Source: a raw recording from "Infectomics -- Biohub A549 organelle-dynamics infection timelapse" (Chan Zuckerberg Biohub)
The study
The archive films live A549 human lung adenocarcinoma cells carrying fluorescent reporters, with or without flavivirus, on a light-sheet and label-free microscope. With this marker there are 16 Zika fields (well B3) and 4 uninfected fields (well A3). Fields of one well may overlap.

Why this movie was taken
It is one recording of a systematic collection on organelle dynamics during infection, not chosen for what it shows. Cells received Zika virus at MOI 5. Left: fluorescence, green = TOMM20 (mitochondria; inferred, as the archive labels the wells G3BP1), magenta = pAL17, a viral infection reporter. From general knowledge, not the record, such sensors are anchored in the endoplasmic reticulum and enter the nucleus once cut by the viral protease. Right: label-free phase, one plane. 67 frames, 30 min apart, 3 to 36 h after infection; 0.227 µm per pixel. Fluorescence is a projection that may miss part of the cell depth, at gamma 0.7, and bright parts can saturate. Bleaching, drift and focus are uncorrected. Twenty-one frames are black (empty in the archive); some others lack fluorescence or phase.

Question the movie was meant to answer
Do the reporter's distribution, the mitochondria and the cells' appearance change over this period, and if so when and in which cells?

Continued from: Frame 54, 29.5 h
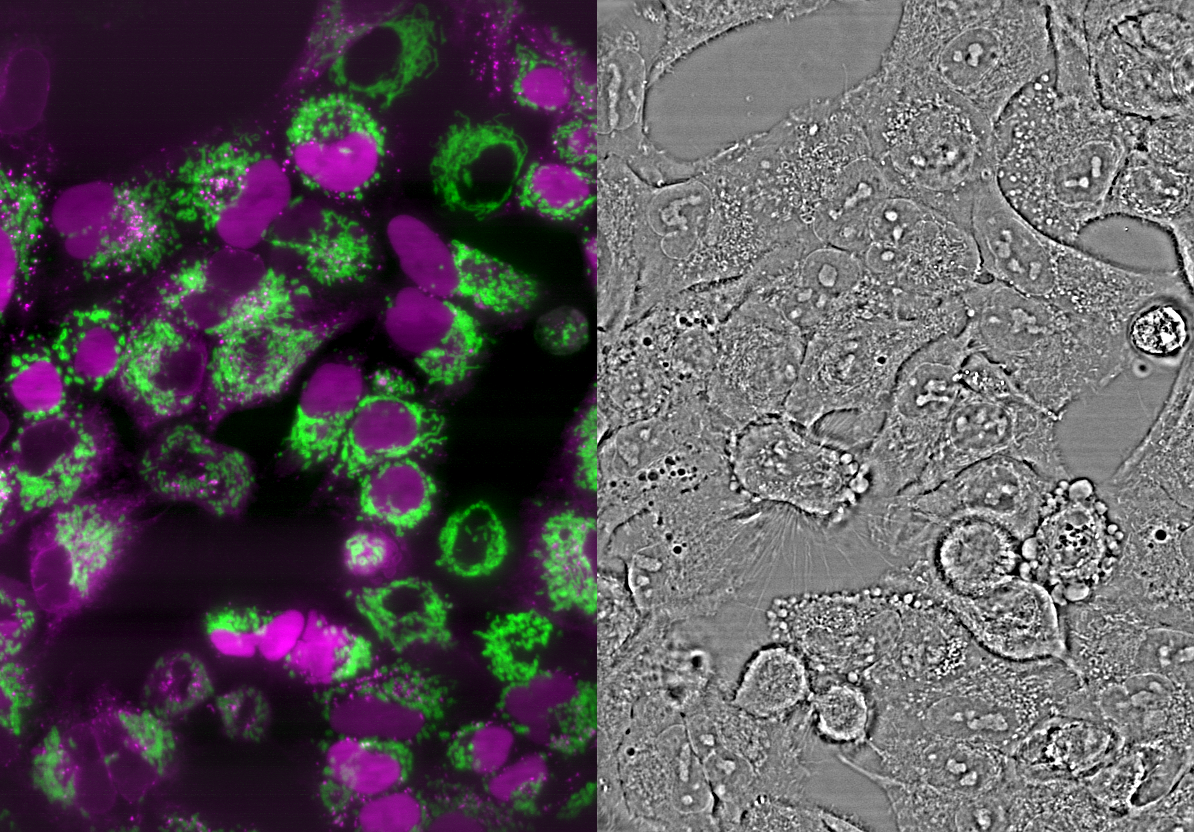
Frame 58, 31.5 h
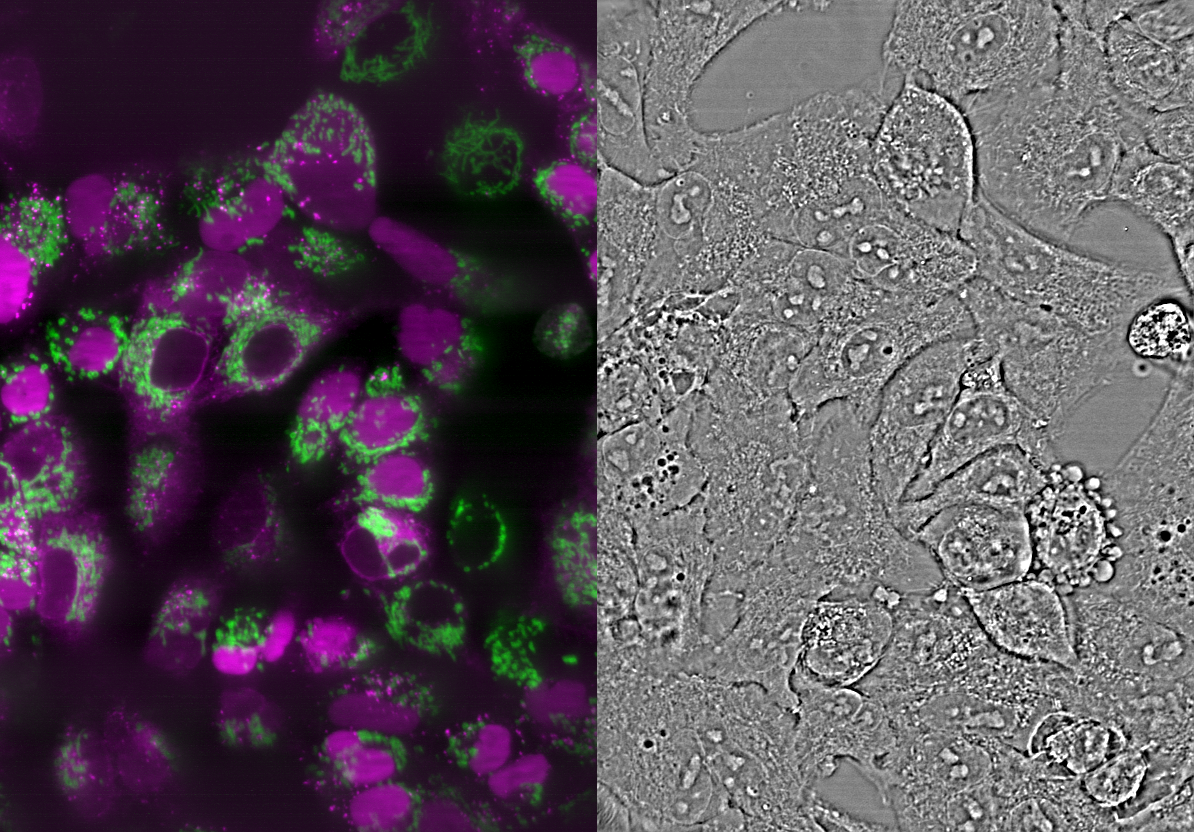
Cells keep cycling, both without and with a strong protease signal. The large central dome was indeed dividing: by 30 h it is two cells with dark nuclei, and both are flat by 31.5 h. The dim-nucleus cell's two daughters flatten too. The upper cell with the hollowed, filled nucleus now contracts into a dome, and its nuclear pAL17 falls to about a quarter of the 30 h level and spreads through the cell, while the neighbouring filled nucleus loses only about a quarter. Weaker imaging cannot explain that difference; nuclear envelope breakdown at entry into mitosis fits best.

The long-rounded cell by the detached pair, which is the binucleate close pair, was not permanently arrested: it begins to enlarge by 30 h and has spread by 31.5 h without a visible division. pAL17 outlines one large dark compartment and a smaller one, with TOMM20 packed between. Mitotic slippage, leaving unequal nuclei, could explain this, but the smaller space may be a vacuole. Similar pAL17 rims around other dark nuclei fit uncut reporter in the nuclear envelope and ER.

The bright daughters survive but diverge. One contracts into a smooth dome around its two lobes; the other stays flat with a bumpy, shrinking pAL17 mass, suggesting nuclear deformation.

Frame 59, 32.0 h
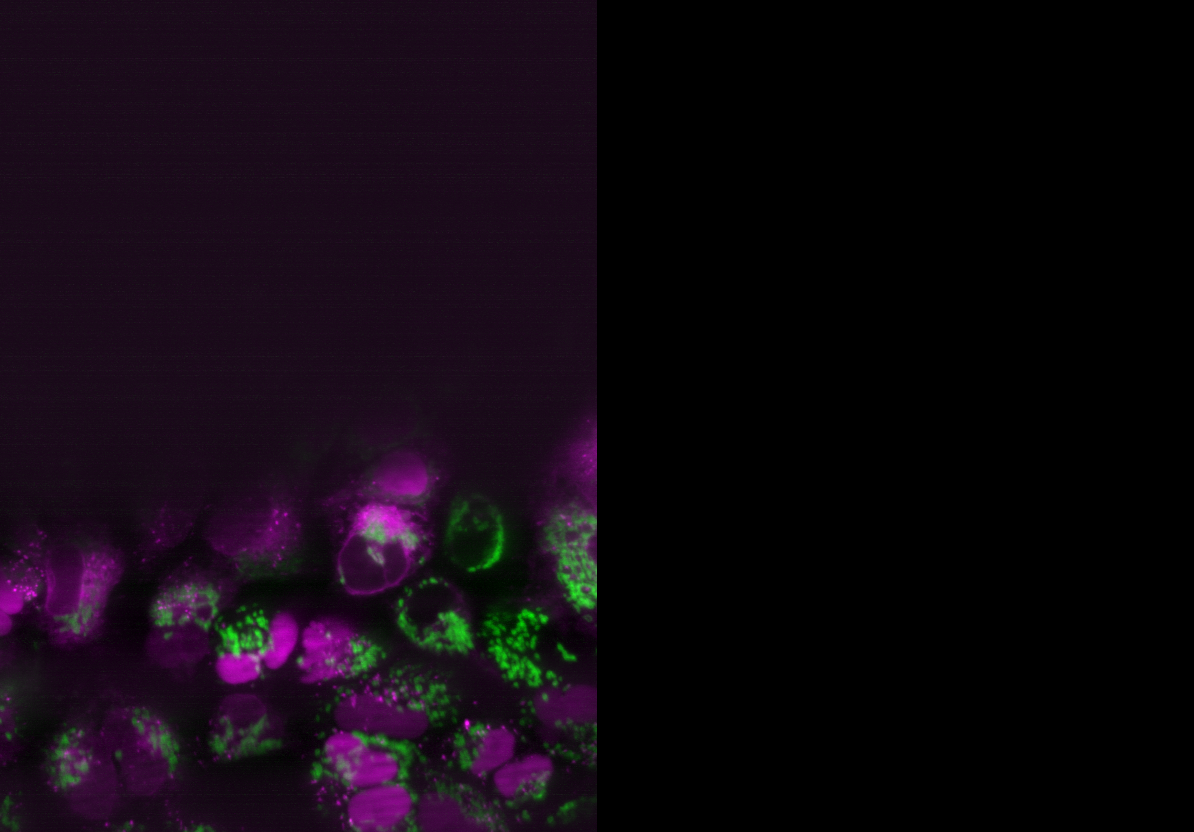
The cell that spread after its long rounding is still rearranging its interior. Its smaller dark compartment now lies directly against the larger one, with only a thin pAL17 partition and a small TOMM20 cluster where a band of mitochondria separated them at 31.5 h. Both interiors look equally dim inside pAL17 rims, which modestly favours two nuclei or one lobed nucleus, as mitotic slippage could leave, but does not exclude a vacuole. pAL17 also concentrates with the mitochondria beside them, perhaps in crowded ER.

The domed bright daughter keeps its two smooth, filled lobes cupping mitochondria, so its nuclear envelopes probably still retain reporter. Its sister's pAL17 mass becomes more ragged and is dotted with mitochondria, consistent with continued nuclear deformation. Dim nuclei nearby stay dim.

A nearly pAL17-free cell at lower right still has short, separate mitochondria, so fragmentation alone cannot identify infection. The blank upper patch is imaging loss, and without phase, cell shape cannot be judged.

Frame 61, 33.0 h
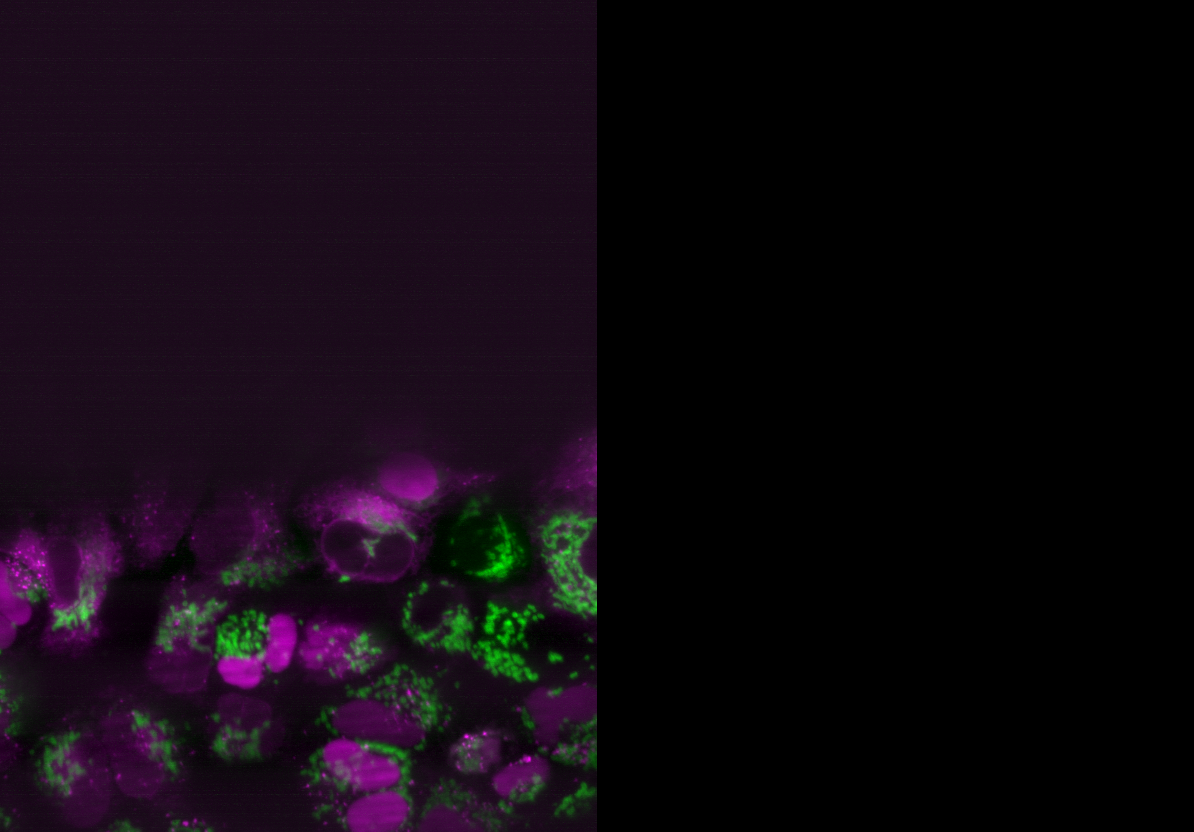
The cell that spread after its long rounding now looks more convincingly like one with two nuclei. Its smaller dark compartment widens through 32.5 h until, at 33 h, two similar-sized compartments lie side by side within pAL17 rims, with TOMM20 wedged between them. Rotation of a two-lobed nucleus could also produce this, and a vacuole is less likely but not excluded. Both interiors stay dark, so nothing indicates reporter cleavage there.

Among the lower-right cells, one of two adjoining cells with filled nuclei changes quickly: by 33 h its distinct nuclear pAL17 is gone, leaving a smaller, hazy body with puncta and diffuse TOMM20. It may be entering mitosis or losing its nuclear envelope in death; without phase I cannot choose. Its neighbour keeps a filled nucleus.

The domed bright daughter retains its two lobes, and its sister's ragged pAL17 mass has not visibly deteriorated further. In a nearly pAL17-free cell, a TOMM20 ring gathers into a one-sided cluster, showing that mitochondria also reorganize where infection cannot be read.

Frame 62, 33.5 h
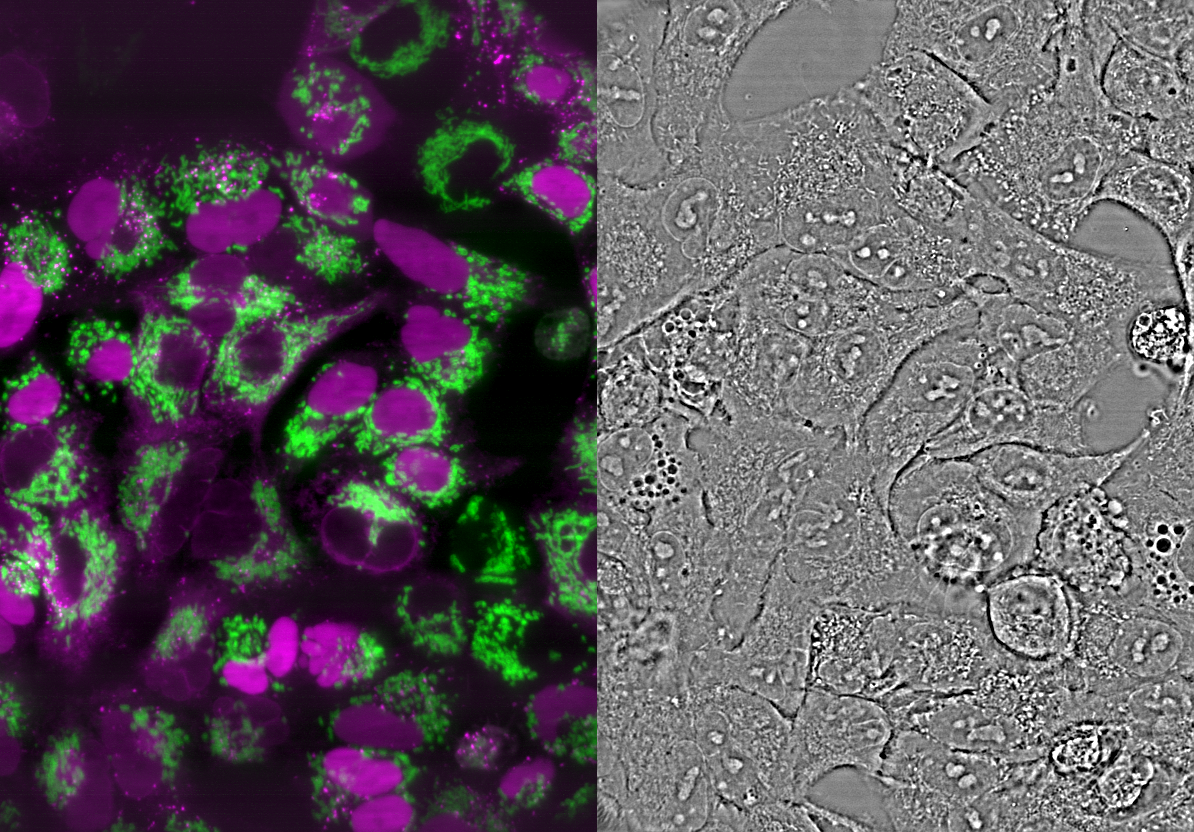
One lower-right cell is now probably dying: the cell that lost its nuclear pAL17 at 33 h is shrunken, granular and knobbly in phase, and its reporter has fallen to about a third of the 31.5 h level. It has not split or formed a smooth mitotic dome, so failure of its nuclear envelope or membranes fits better than mitosis. Its nucleus had been filled, making it a candidate for virus-linked death, though uninfected cells also die. Its neighbour keeps nuclear reporter and much the same raised outline it had at 29.5 h, so nothing shows that it is dying.

Returning fluorescence shows that the upper cell with the hollowed nucleus has divided: two adjoining cells take its place, each with short mitochondria and only patchy nuclear pAL17, as expected while reporter re-enters new nuclei. Elsewhere many nuclei are filled, while several central nuclei stay dark within threadlike TOMM20 networks, so protease activity remains undetected there.

The bright daughters' region is flat again. One keeps two filled lobes around its mitochondria and the other its ragged pAL17 mass, so contraction did not lead to collapse.

The long-rounded cell retains two dark, pAL17-rimmed compartments, but bright granules in phase hide any nucleoli, leaving their nuclear identity unproven. The nearly pAL17-free cell beside it blebs heavily with elongated mitochondria, showing that blebbing does not require detectable protease activity.

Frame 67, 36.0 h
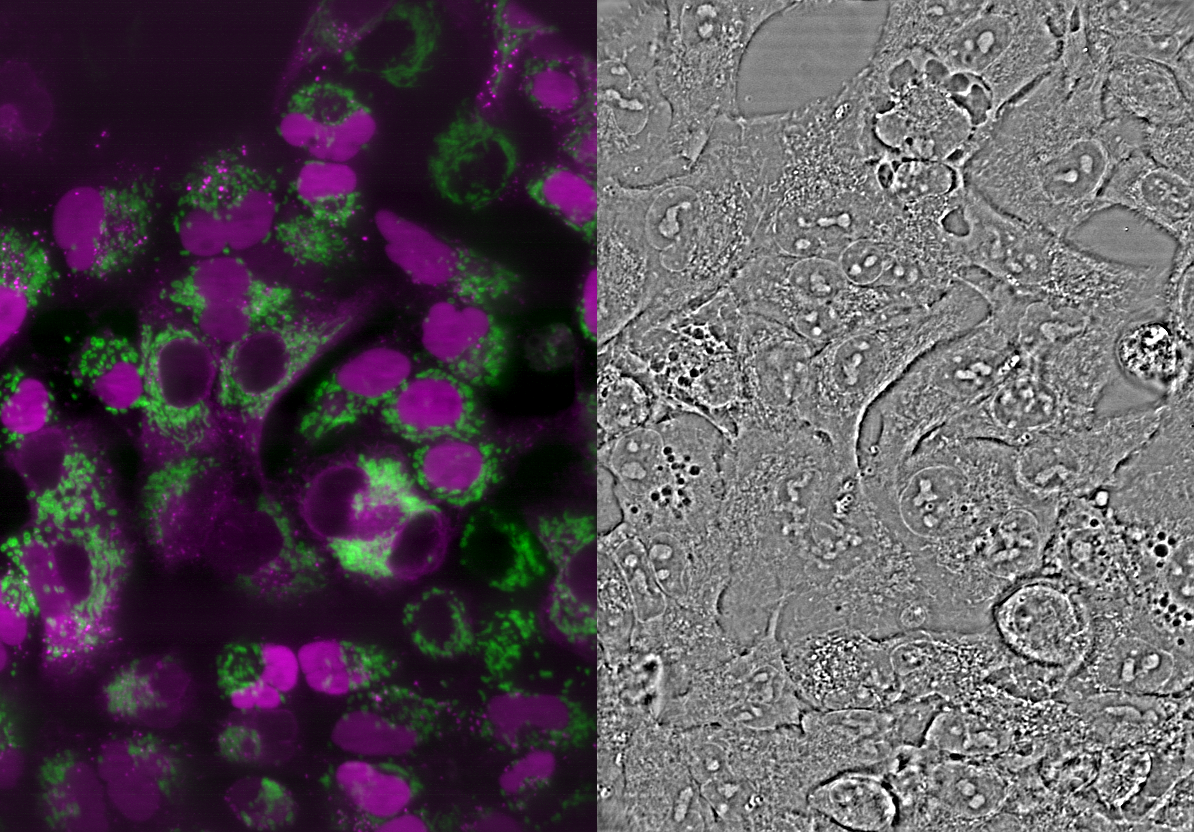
By 36 h probable Zika protease activity still divides this patch: many nuclei are filled, some beside short mitochondria, while the central nuclei stay dark within threadlike TOMM20 networks. Two neighbouring cells at the upper edge change most. These daughters of the cell with the hollowed nucleus refill with pAL17 between 33.5 and 35 h, as re-import of already cleaved reporter would produce. One nucleus again cups a mass of mitochondria, so the hollow re-forms soon after division. From 34 h both cells become bordered by smooth, rounded pockets, which could be blebs, vacuoles or gaps left by retraction. Zika induces vacuoles in neural progenitors (PMC9555206), but phase alone cannot identify these. The nuclei still retain reporter.

The long-rounded cell's two dark compartments move apart from 34 h as mitochondria fill the space between. Phase now shows a nuclear outline and nucleolus-like bodies in both, making two nuclei very likely.

The ragged bright daughter's pAL17 mass becomes smooth and compact, so I was wrong to read steady nuclear deterioration. At lower right, the cell that lost nuclear pAL17 fades to background in both channels by 34.5 h, which strengthens the reading of death, while its neighbour keeps a filled nucleus. The heavily blebbing, nearly pAL17-free cell flattens again.

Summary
A549 cells kept moving, contracting and dividing while Zika's protease probably became active in some of them. In other studies, flaviviral protease acts at the ER; if pAL17 works as expected, cutting frees it into the nucleus (PMC9640912). From 3 to 13.5 h nuclear pAL17 held or fell, and most TOMM20 networks stayed threadlike. Nuclear filling began by 15.5 to 16 h in two upper cells and one below the close pair, and a vacuolated edge cell followed by 18.5 h. By 24.5 h filling was widespread, and by 36 h many nuclei were filled beside dark ones. Division continued in both states. Three cells with filled nuclei divided, by about 21 h, 26.5 h and 33.5 h, each dispersing its reporter and then refilling the daughters' nuclei; a dark-nucleus cell divided by 30 h. Blebbing often reversed, starting with the detached pair at 8.5 to 9.5 h. Three cells probably died: one fragmented by 24.5 h and dwindled, one collapsed into a ball by 24.5 h and never respread, and one with a filled nucleus shrank and vanished by 34.5 h. The patch as a whole survived to 36 h.

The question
Partly. The reporter clearly redistributes, from about 15.5 to 18.5 h in the first cells and later in others, while several central nuclei remain dark. The area as bright as a filled nucleus rose from 0.5% of the field at 15.5 h to nearly 8% at 35 h; in two uninfected fields it fell from 7% at 3 h to 0.3% or less at 36 h, and a second Zika field also showed filling. This links the change to infection, although no viral stain proves it cell by cell. Mitochondria give no clear answer: some filled cells have very short fragments, but fragment size fell just as much in uninfected fields, and filled and dark cells overlap. Rounding, division and blebbing also occur without virus. Two of the three probable deaths followed a rise in nuclear pAL17, too few to credit to Zika when uninfected fields contain blebbed remnants. Missing frames and fading fluorescence blur timing.

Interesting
1. Several filled nuclei become lobed or notched around a mass of mitochondria (24.5 to 36 h), and one hollow was rebuilt soon after its cell divided. In A549 cells Zika replication vesicles cluster on one side of the nucleus (PMC13288479), so such a mass may indent it. The shape is clear, the cause a guess; live ER and nuclear-envelope markers plus viral RNA staining, compared with uninfected cells, would test it.

2. The binucleate close pair rounds up by 22 h, stays round for about 8 h without dividing, then spreads with two nuclei (36 h). Its identity and outcome are well supported by continuous position and visible nucleoli. Mitotic arrest with slippage is the likely but unproven cause; a role for Zika is unknown, since its nuclei stayed dark. Histone and tubulin markers would test it.

3. Some cells keep dark nuclei within pAL17 rims or cytoplasm despite MOI 5, and some such cells divide. They may be uninfected, slow to infect or restricting replication, or protease activity may be below detection. Because filled daughters inherit cut reporter, some filling reflects lineage and not new infection. The contrast is convincing, its cause unknown; tracking lineages, then staining viral RNA and interferon-response proteins, would test it.

